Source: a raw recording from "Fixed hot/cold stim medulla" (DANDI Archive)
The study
The authors image live larval zebrafish while the water flowing past them is warmed and cooled, to ask how neurons of the medulla represent hot and cold. Optical planes were recorded one after another, each during its own run of the same roughly 18 min sequence.

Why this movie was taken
It is one recording of many, plane index 0 of fish 91 (6 days post fertilisation, nac -/-; Elavl3-H2B:GCaMP6s), not chosen for what it shows and possibly uneventful. The plane was aimed at the medulla; neighbouring regions may be included. The indicator sits in neuronal nuclei: each small spot is a nucleus, brighter when its neuron is active. One grey panel, 0-1068 s, 171 frames, each a 6.3 s average of 15 raw frames, so fast events are blurred. Pixels 0.893 µm; light smoothing, fixed contrast, no motion or bleaching correction; focus may drift, and the picture may be rotated or mirrored. Approximate temperatures: 24.5 °C at start; cooling 34-80 s to 19.7; warming in steps 80-224 s to 32.0; cooling 310-416 s to 19.7; warming 499-550 s to 24.2 and 630-667 s to 30.4; cooling 738-811 s to 26.0 and 871-926 s to 19.3; warming 972-1015 s to 26.9; cooling 1029-1053 s; warming to the end.

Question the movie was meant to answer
Does the brightness of nuclei in this plane change with water temperature, and if so where and when?

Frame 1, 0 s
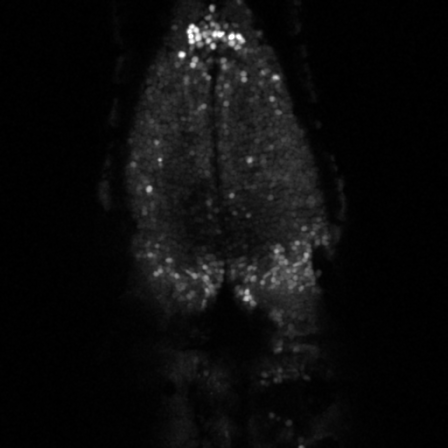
This is probably the dorsal hindbrain of a 6-day-old zebrafish larva, with a calcium sensor in its neuronal nuclei. Two broad halves packed with dim nuclei and split by a dark midline taper toward the tail, as the medulla does. At the narrow tail end a compact cluster of bright nuclei arches across the midline, probably in or near the area postrema, which in zebrafish lies at the dorsal junction of hindbrain and spinal cord (PMC5770639). Toward the nose, a brighter band of rostral medulla or cerebellum borders a dark cleft, probably part of the fourth ventricle; two fainter lobes beyond it are probably cerebellum or tectum. The targeted medulla would then fill most of the field.

In other work on larval zebrafish, trigeminal neurons sense skin temperature and pass it to hindbrain circuits, which separate absolute level from rate of change, and heating from cooling, to adjust swimming. Nuclear GCaMP6s reports spiking slowly, over seconds. The coming ramps ask which neurons follow temperature and which answer only to its change.

At 24.5 °C most medullary nuclei are dim, while the caudal cluster and rostral band are brighter. One frame cannot separate ongoing firing from higher indicator expression, so tuning must be judged from each nucleus's later changes.

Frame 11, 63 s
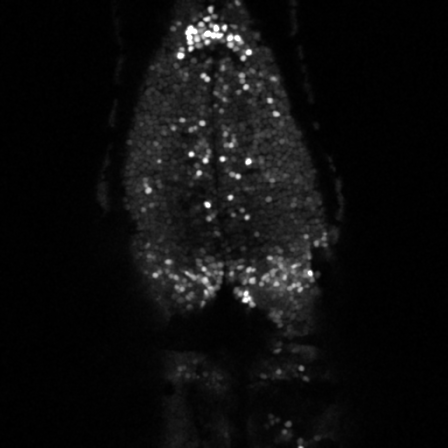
Partway through the first cooling, a sparse, bilateral set of neurons flanking the midline of the medulla fires almost together. These paramedian nuclei stay dim up to 50 s, begin to brighten at 57 s and about half are bright at 63 s, when the water is near 21.5 °C. The caudal midline cluster strengthens, and nuclei ahead of the cleft are brighter, while most medullary nuclei barely change. The tissue jumps slightly at 57 s and its texture changes, so a movement or swim attempt, with some change of depth, accompanies the onset. The clustering of the brightest cells beside the midline on both sides makes a focus shift unlikely as the whole cause.

A cold threshold or an integrated cooling signal could explain the delay. However, some of the paramedian nuclei also lit briefly at 6-13 s, before cooling, so the burst could be a spontaneous or swim-related event that cooling merely makes more likely. Nuclei far ahead of the cleft rise earlier, by 44-50 s, before the movement, making them better candidates for following cooling, although they were faintly visible at 0 s. Later ramps must decide.

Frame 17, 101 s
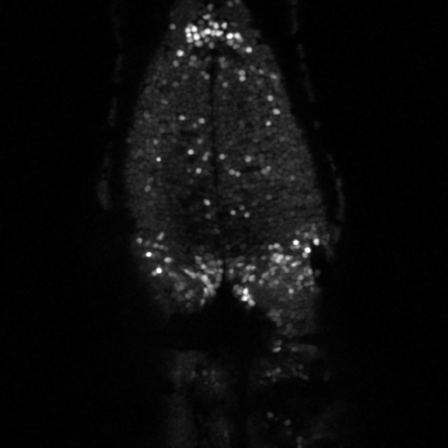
The paramedian medullary neurons stay active through the end of cooling, then quieten once warming is under way. Several toward the rostral end of this group, on both sides of the midline, peak near 82-88 s, around the coldest water, and most of the group dims between 94 and 101 s, as the water warms through about 22-23 °C, close to the temperature at which it switched on. The nuclei far ahead of the cleft peak at 82 s and fade with them. Holding on for over 30 s makes a single brief swim-related burst less likely, and the fall near the onset temperature favours cold-level coding, though a slowly decaying cooling signal is possible; sensor decay adds to the lag.

As these cells quieten, another set takes over: nuclei at the lateral edges of the medulla's rostral border brighten, on one side from about 82 s and on the other from 88 s, with more by 101 s. They may signal warming, though some lateral nuclei on the first side began rising at 69-75 s, while the water was still cooling. The tissue creeps slightly tailward, but opposite changes in different cells are hard to explain by drift alone. One reversal cannot establish tuning.

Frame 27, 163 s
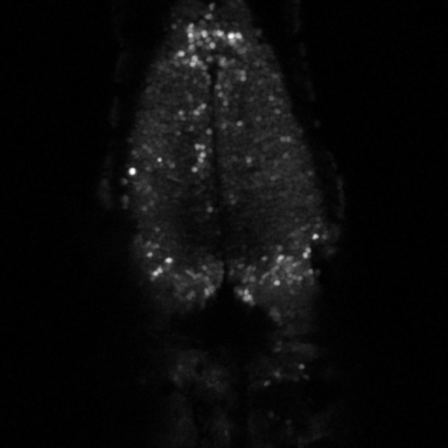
Early rewarming leaves this plane unusually quiet. The paramedian neurons are almost all dim by 113 s and stay so to 144 s, apart from a faint flicker near 132 s, and most of the caudal cluster fades too. This fits release from a cold-linked signal, but also a lull between bouts of activity. Two neurons at the rostral edge of the caudal cluster do the opposite: they were dim in the cold and are bright from 113 s, so cold may silence them, unless they left focus.

The lateral neurons at the rostral border also fade, mostly between 119 and 144 s, while temperature is nearly steady at 24 °C. That weakens the idea that they signal warming level; a response to warming's onset, or activity unrelated to temperature, remains possible.

At 151 s the nuclei are smeared, so the brain moved within the average, probably because the larva struggled or tried to swim. The caudal cluster brightens with this movement and is still bright at 163 s. By 163 s a paramedian row, mainly on one side, is also active at roughly 28 °C, but it is not the pattern seen in the cold and is much weaker overall, so it does not show that the cold-period cells fire in warm water. Tissue texture has changed too, so some cells may be newly in focus.

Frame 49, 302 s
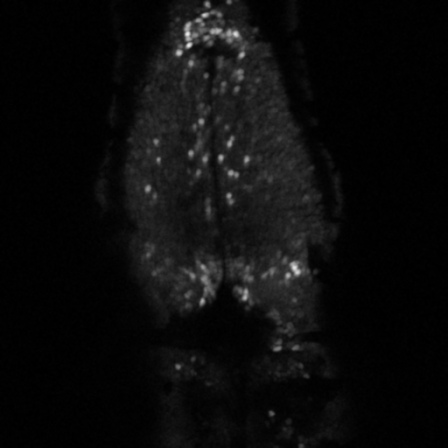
With the water warm, activity in this plane follows movements and recurring brain states, while the strong cold-period firing stays absent. The lateral border neurons fire strongly at 207 s, mainly on one side, while the caudal cluster dims. A smear at 214 s marks a movement or swim attempt; the caudal cluster brightens with it and a paramedian row follows, weakly, at 214-232 s. From 239-258 s the balance reverses again, although the water is by then held near 32 °C. Some border neurons on one side fire repeatedly through this hold, so heat may favour them. Arousal or swimming could drive the switching, but behaviour is not visible here.

Paramedian neurons on both sides are briefly brighter at 276 and 302 s, both frames smeared by movement, and mostly dim between. Their average stays less than half that at the first cold peak, and the streaked tissue suggests a depth shift, so some may be newly in focus. These brief events show that movement can recruit some of the cells in warm water; they say little against a cold-linked drive.

A nucleus far ahead of the cleft is visible at 302 s, but far below its cold-period level, so cold-following there remains open.

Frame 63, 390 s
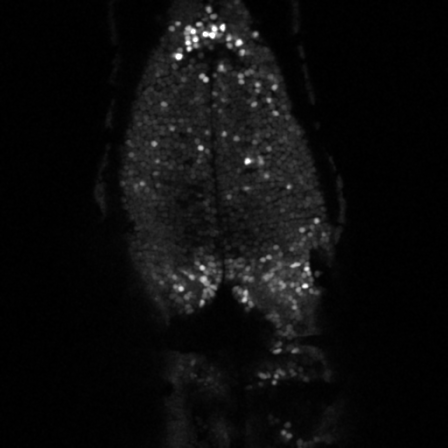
As the water cools from about 32 °C to roughly 22.6 °C, the caudal midline cluster becomes progressively more active, with its nuclei brightening from 346 s to 390 s. Nuclei ahead of the cleft, mainly on one side, also build up from 333 s, and a far rostral group stands out by 390 s. Its rise comes at a temperature like that of the first cooling, which supports cold-related drive there, though these may not all be the same cells. Two neurons at the edge of the caudal cluster instead fade as the water cools, as they did in the first ramp.

The paramedian neurons are almost all dim by 314 s and have not returned as a group. The tissue sharpens then, so the end of movement contributes. One neuron beside the midline brightens gradually through the ramp.

The lateral border cluster fires strongly at 314-333 s, then is dim by 346 s, once the water has fallen below about 28 °C, so its firing was confined to the hot period. By 390 s other border and rostral-band nuclei, plus scattered medullary ones, are brighter. Slow focus drift or rising arousal could mimic cold tuning, so rewarming is the useful test.

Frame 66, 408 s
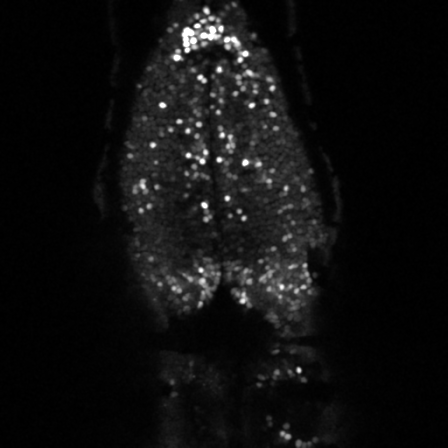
Near the end of the second cooling, the paramedian medullary neurons fire together again on both sides of the midline, joined by lateral and more rostral neurons and by stronger activity in the caudal cluster. A few already brighten at 396 s, near 22 °C; by 408 s, near 20.6 °C, about 70% are bright. The first-ramp burst came at about 21.5 °C. Two onsets so close in temperature, with only brief and weaker events in warm water between, make cold the leading explanation.

At 402 s the nuclei smear, probably because the larva struggled or tried to swim, and recruitment leaps across that moment, as it did at 57 s. Movements in warm water at 151, 214, 276 and 302 s were followed by only small paramedian responses, so movement alone is not enough; cold may provoke the movement, prime the cells, or both. The tissue also settles at a depth like that of the first cold period, so some nuclei may have entered focus, although many landmark nuclei persist.

The far rostral cluster stays bright, while several nuclei nearer the cleft dim, so the region ahead of the cleft does not respond uniformly.

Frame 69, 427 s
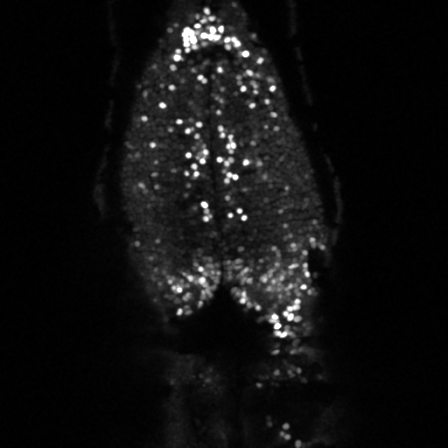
As the water reaches about 19.7 °C, a tight group of neurons at the outer, front edge of the rostral band, beside the cleft, switches on abruptly. Nearly all are dim at 408 s, several shine by 415 s, and neighbours join by 421 s and stay bright at 427 s. A smaller group at the matching edge on the other side fires too, with fewer and dimmer nuclei, so the burst is bilateral but uneven; a tilted plane could explain the imbalance. If the band is cerebellum they may be granule cells sharing input. Nearby landmark nuclei persist, so defocus alone is unlikely. The onset, near 20 °C, could reflect a colder threshold than that of the paramedian neurons, or the recent movement.

The caudal cluster and paramedian neurons remain active, and several paramedian ones strengthen to a peak at 427 s, so their firing outlasts the ramp's end, as in the first cold period. Lateral medullary neurons that joined at 408 s fade, a transient that resembles a movement response. If the outer group belongs to the lateral border set, the alternation proposed at 302 s is not strict. Some far rostral nuclei dim slightly despite sustained cold, so any cold signal there may partly adapt.

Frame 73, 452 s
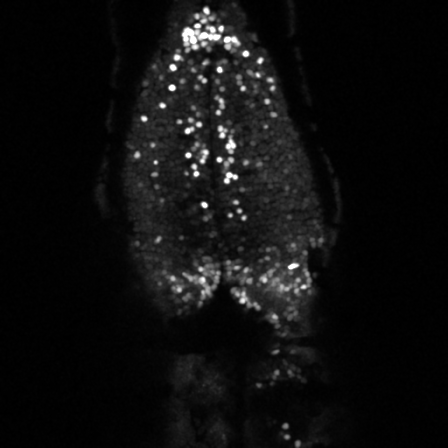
With the water held near 19.5 °C, the outer rostral group falls silent on both sides, so its firing was a transient rather than a report of steady cold. Its nuclei dim together and smoothly from 427 s to 452 s, when mostly faint ones remain. That shared decline looks like calcium and sensor signal decaying after a brief common burst, perhaps an adapting response to reaching about 20 °C or an event linked to the movement at 402 s. Neighbours along the cleft keep their brightness, which argues against a general focus loss.

The caudal cluster and most paramedian neurons instead stay active through more than 30 s of nearly constant cold; about 70% of the paramedian nuclei are as bright as before. This fits a cold-level drive or a persistent aroused state; rewarming should help separate them. The paramedian set is not uniform: one rostral nucleus fades while another, across the midline, brightens by 446 s.

Elsewhere, an elongated nucleus near the outer rostral border brightens to a peak at 446 s, and several caudal medullary nuclei brighten on one side while others fade opposite, all without a marked temperature change. Three far rostral nuclei persist, so sustained cold drive remains possible for them.

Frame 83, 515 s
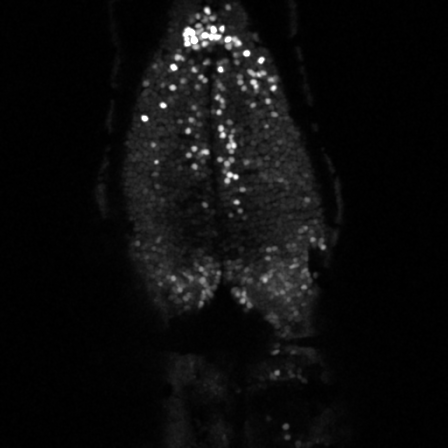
Paramedian neurons remain active through the cold hold, but their strength and membership waver. The group sags on both sides of the midline from 452 to 484 s, by roughly a quarter on average, with about half of its nuclei still clearly bright. It then strengthens by 496 s, together with a row of caudal medullary neurons on one side, before warming starts at 499 s. Partial adaptation followed by renewed drive, perhaps from arousal or a swim attempt, would fit; the water is also still creeping toward its coldest, 18.5 °C. A few nuclei vanish as others appear between 484 and 496 s, so a small depth shift may contribute. The activity is therefore compatible with a cold-linked drive, though not with a fixed readout of temperature.

The caudal cluster stays active throughout. By 515 s, early in the warming and near 20 °C, the paramedian group dims again while a caudal medullary cluster and a few lateral border nuclei brighten, mainly on one side, which resembles the earlier alternation.

Far rostral nuclei persist but weaken, partly before warming, so any cold signal there probably adapts.

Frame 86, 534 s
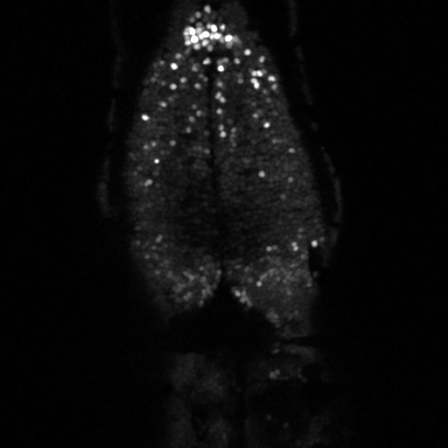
Paramedian neurons switch off as the water warms to roughly 22.4 °C. Their rostral nuclei fade together on both sides of the midline, nearly vanishing by 534 s, and the group's average returns almost to its pre-cold level. This smooth decline looks like calcium and sensor signal decaying after firing has stopped or dropped. The sag between 452 and 484 s in steady cold left about half of the group bright; this near-complete loss came only with warming, as in the first ramp, so release from cold is the likelier cause. Several caudal nuclei beside the midline persist, so the paramedian set does not act as one unit.

The caudal cluster stays active, while a one-sided group of neurons near it strengthens by 528 s and a few scattered medullary neurons switch on at different times. Some lateral border nuclei brighten by 534 s, but much of the rostral band dims, so this is not a broad warming response. These opposite changes argue against a general focus loss.

The far rostral nuclei fade mainly after warming begins, as they did during the first rewarming. This supports cold-linked drive, although their weakening began earlier.

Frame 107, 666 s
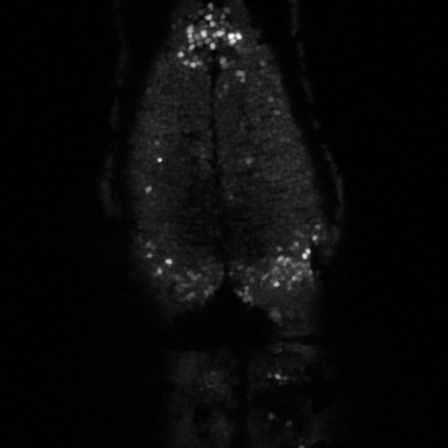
The medulla quietens as the second rewarming ends, and later changes follow movements more than temperature. Caudal medullary and paramedian nuclei dim sharply by 553 s, and two neurons beside the caudal cluster that were silent in cold become bright again during this recovery. The caudal cluster fades more slowly, rebounds at 591 s after a smear at 584 s, and is mostly dim at 622-641 s. In steady water near 25 °C, a short paramedian row on one side, faint at 553-578 s, is bright at 603-622 s, then fades by 641 s. Its pattern differs from that seen in the cold, so it is probably a separate set beside those cells; a small depth shift may account for some nuclei swapped.

Lateral border neurons start brightening on one side by 603 s, before warming resumes, and are strong on both sides by 641 s. The first side stays strong near 30 °C, as at 207 s, so heat may enhance activity it does not start. The caudal cluster reactivates with another smear at 653 s and is bright at 666 s, so the two sets can be active together. Its repeated rise with movement suggests a link to swimming or arousal.

The far rostral nuclei are faintly visible from 603 to 666 s, but at roughly a third or less of their cold-period brightness, so their cold-linked drive still stands.

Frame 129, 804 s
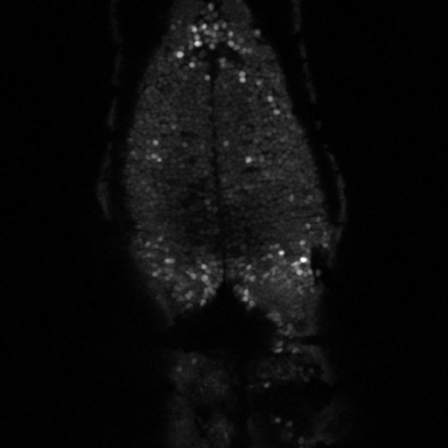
Some paramedian neurons fire a brief, weak burst on both sides of the midline in water still near 28 °C. The group is mostly quiet through the warm hold, apart from one neuron bright at 691 s that slowly fades. At 779 s, about 40 s into the third cooling, a few paramedian nuclei and scattered lateral medullary ones are bright, and nearly all have dimmed by 804 s though cooling continues. Only about 15% of the paramedian nuclei reach a clear brightness, against half or more in both cold periods, and the pattern only partly resembles the cold one. Early cooling in warm water therefore does not by itself produce the cold-period response, which speaks against a pure cooling-rate signal and leaves a cold threshold intact. The smears at 685 and 710 s suggest movement, and the caudal cluster rises a little with each, yet no such paramedian burst follows, so movement alone is not sufficient.

The caudal cluster otherwise dims between 691 and 779 s, then recovers slightly by 804 s. Lateral border neurons stay active, with different members taking turns; a few on one side fire strongly only in this hot hold and the previous one. Rostral-band nuclei beside the cleft and the far rostral nuclei are slightly clearer at 804 s, but sharper tissue texture suggests a depth shift may contribute.

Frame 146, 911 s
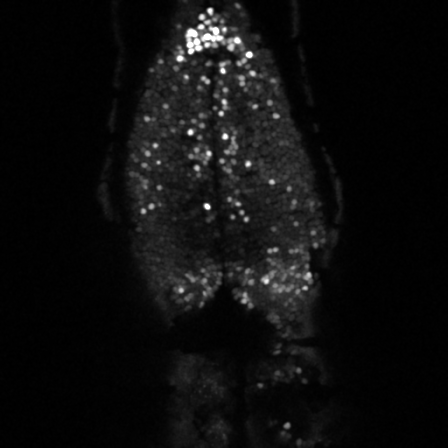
Cooling again brings broad recruitment, with paramedian neurons on both sides of the midline, scattered lateral medullary neurons and the caudal cluster firing together by 911 s. Most of these nuclei are dim through the mild hold near 25 °C. A one-sided row beside the caudal midline appears by 880 s, near 23.6 °C, and the rest join between 905 s (about 21.3 °C) and 911 s (about 20.7 °C). All three ramps to below 20 °C have now recruited this group near 20.5-22 °C, so cold is the most consistent trigger. As at 57 and 402 s, the jump coincides with a smear, here at 905 s, and with a change of tissue depth. Cold may act partly through a swim attempt, and some nuclei may have entered focus, but similar movements in warm water recruited few of these cells, and several caudal and lateral landmark nuclei persist.

The caudal cluster brightens slightly by 854 s in nearly steady water, then intensifies sharply during cooling, so cooling may amplify rising activity. One rostral paramedian neuron switches on by 842 s, before cooling.

Border and rostral-band neurons strengthen on one side at the same time, so they do not simply alternate with the paramedian set. Nuclei ahead of the cleft also brighten, and the far rostral group rises from about 890 s, before the movement, as in the earlier ramps.

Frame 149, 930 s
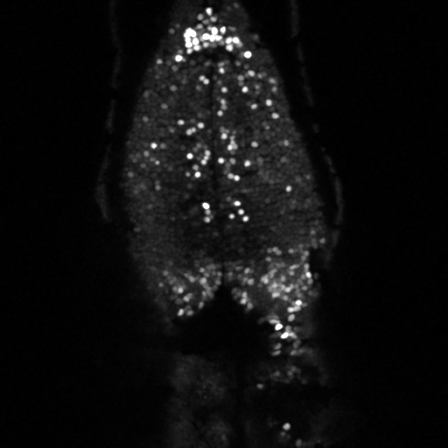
As the water nears its coldest, about 19.3 °C, neurons at the outer, front edge of the rostral band switch on in another burst. One nucleus is bright by 917 s, near 20.2 °C; many more join by 924 s and remain bright at 930 s, with a smaller group firing at the opposite edge. This repeats the burst of 415-427 s at nearly the same temperature. Because it begins before cooling ends, a threshold near 20 °C fits better than a signal of the ramp's end; in the first ramp, which touched that level only briefly, these cells barely rose. A movement preceded both bursts by about 12 s, so a delayed effect of swimming is not excluded. Landmarks along the cleft persist, but some of the new nuclei may have entered focus.

The medulla also repeats its second-ramp sequence: many lateral nuclei fade on one side, while paired rostral paramedian nuclei hold or strengthen and the caudal cluster stays active. Cooling thus probably recruits these populations in stages. The far rostral nuclei persist, but several nuclei just ahead of the cleft dim, so cold drive there is still uneven.

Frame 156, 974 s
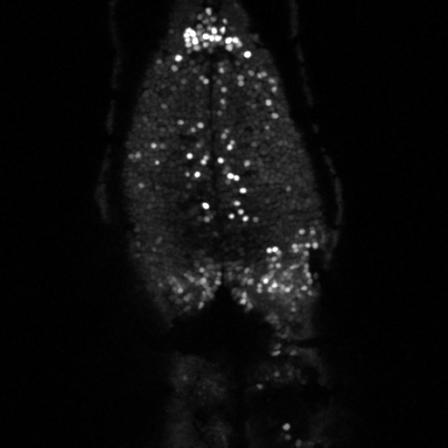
With the water held near 19 °C, the outer rostral group falls silent again on both sides, as it did in the second cold hold. Its nuclei dim together from 936 s and have lost most of their brightness by 955 s. These neurons probably give an adapting response to reaching strong cold, or to a linked event, rather than a report of cold level. A slight depth shift between 942 and 955 s may exaggerate the loss.

Lateral border neurons on the stronger side take over: a few nuclei flare by 955 s, and others join further out and nearer the cleft by 974 s. Most of this precedes warming at 972 s, so warming did not start it.

Many paramedian neurons and the caudal cluster stay bright for over 40 s of steady cold, suggesting continued firing rather than sensor decay alone. Paramedian membership still shifts: one rostral neuron peaks around 955-961 s, then fades, while another, just caudal to it, strengthens to 974 s. Many lateral medullary neurons have quietened. The far rostral nuclei persist, and warming is too recent to test them.

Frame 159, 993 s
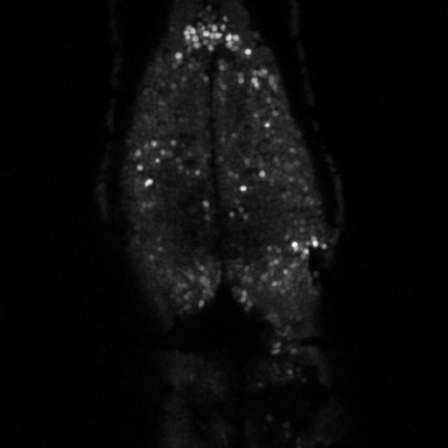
Rewarming from 19.3 °C to roughly 22 °C coincides with a broad quietening of cold-period activity. Paramedian neurons fade together on both sides of the midline, slightly by 980 s, by about half at 986 s, and nearly to their warm level by 993 s, leaving one rostral cell still bright. Their graded decline fits calcium and sensor signal decaying after firing drops. All three cold periods have now ended this way, at about 20-23 °C, close to the temperatures at which the group switched on; this favours a drive tied to cold level, even though its strength wavered within the cold holds.

The caudal cluster weakens more slowly, and much of the rostral band dims. The outermost border neurons stay strong, with one brightening by 986 s, while their inner neighbours fade, so the border set divides.

The far rostral nuclei fall to faint by 986-993 s, as they did in earlier rewarmings. This again supports cold-linked drive.

Lateral and caudal medullary neurons appear brighter at 993 s, perhaps responding to warming, but softer texture then suggests a depth shift that may create some of this and exaggerate the losses.

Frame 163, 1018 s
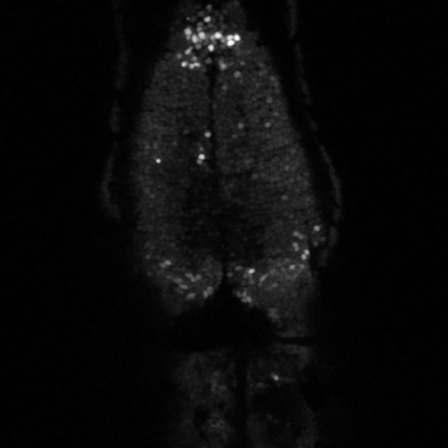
A short row of paramedian neurons on one side switches on during the last part of warming, so the quietening at 993 s did not silence every cell beside the midline. Its nuclei are faintly visible at 999 s, near 23 °C, clear by 1011 s, and two remain bright at 1018 s, near 27 °C. The smear at 1005 s suggests a struggle or swim attempt, but the row was already appearing. Its pattern does not match the cold-period set and resembles the one-sided row that fired in steady water at 603 s, so a separate, spontaneously active group is as plausible as a response to warming.

Lateral medullary neurons are most numerous at 999 s, then mostly dim by 1018 s despite continued warmth, arguing against a warm-level signal. However, the brain settles at a different depth after the movement: tissue texture ahead of the cleft changes, and nuclei beside the cleft disappear, so these losses, and the nuclei newly bright at the edge of the still-active caudal cluster, may be partly a plane change. Two of those edge neurons were, however, silent in every cold period and bright otherwise, so release from cold is also possible.

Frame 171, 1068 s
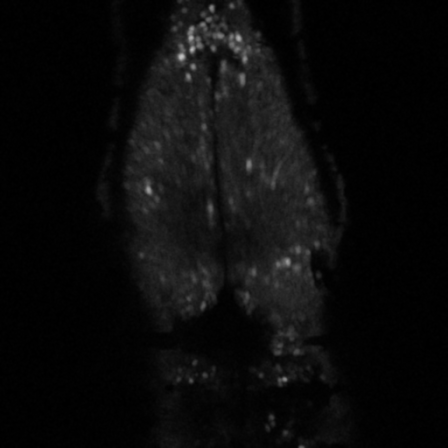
The paramedian neurons and caudal cluster quieten through the brief cooling at 1029-1053 s, without the bilateral burst seen on all three deeper ramps. This cooling stops at about 25 °C, well above the 20.5-22 °C at which the burst appeared, so its absence fits a requirement for colder water, although the changed depth makes this a weak test. The one-sided paramedian row is already weaker by 1037 s and fades gradually to 1062 s, apart from one member that strengthens slightly by 1049 s; this looks like calcium decay after firing drops.

One rostral-band neuron near the midline flares at 1024-1037 s, then dims. The lateral border neurons on one side fade, then a band of them brightens from 1043 s, during cooling, and strengthens by 1062 s. A lone lateral medullary neuron also switches on around 1049-1062 s.

By 1062 s the plane has shifted again, and nuclei far ahead of the cleft become faintly visible. Streaked nuclei at 1068 s suggest a final struggle or swim attempt. Overall, cold recruits several groups in every deep ramp, with movement and adaptation shaping how strongly they fire.

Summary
In larval zebrafish, trigeminal neurons sense water temperature and pass it to hindbrain circuits that adjust swimming; this comes from other work. This plane probably shows the dorsal medulla, with its tail end at a bright midline cluster near the area postrema, and part of the cerebellum or tectum beyond the ventricle. Most neurons stay dim while sparse groups fire strongly in the cold.

Paramedian medullary neurons on both sides of the midline switched on in all three deep coolings (about 63, 408 and 911 s), near 20.5-22 °C, stayed active through the cold and switched off in each rewarming near 20-23 °C. The caudal cluster and a far rostral group were also strongest in the cold. An outer rostral group fired briefly near 20 °C in the second and third coolings, unevenly on both sides. Lateral border neurons varied more freely. Each paramedian onset came with a small movement, but movements in warm water recruited these cells only weakly.

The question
Yes, mainly to cold. Of 345 nuclei followed, 137 vary strongly and inversely with temperature (correlation below -0.5) and only three strongly with it. The clearest change is in the paramedian medulla: about 20% bright at 402 s, 70% at 408 s, 60% at 930 s, under 10% at 993 s. Brief events in warm water were less than half as strong on average and often involved other cells. The firing is not a plain thermometer: it sags and recovers within the cold (452-496 s), and the outer group adapts within about 30 s. Warm-preferring cells are few: two beside the caudal cluster fall dim in every cold period, and some border neurons fire most in the hot holds (239-333, 697-760 s). The tissue shifts depth with temperature, which could exaggerate these changes. A neighbouring plane of the same fish, recorded in a separate run, shows paramedian neurons at the same positions active in all three cold periods, and they are dim there in warmer water at fairly similar depth, so focus is unlikely to be the whole cause.

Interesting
1. The outer rostral burst recurs at 415-452 and 917-955 s, beginning just before cooling ends, and barely appears in the first ramp. It may be an adapting response to water below about 20 °C, perhaps in granule cells. Confidence is moderate in the recurrence, low in the cause. Test: hold at 21, 20 and 19 °C, varying cooling rate, with volume imaging.

2. Paramedian onset jumps with a movement at 57, 402 and 905 s, yet movements at 653-710 s in warm water do little. Cold may gate a swim-related input, or provoke the swim. Confidence is moderate. Test: record fictive swimming under paralysis during slow cooling.

3. The caudal cluster rises in the cold and also with movements in warm water (151, 214, 302, 584, 653 s), perhaps marking arousal or body state. Confidence is low, because its identity is inferred from position and movement shifts focus. Test: label area postrema neurons and repeat the ramps with tail tracking.

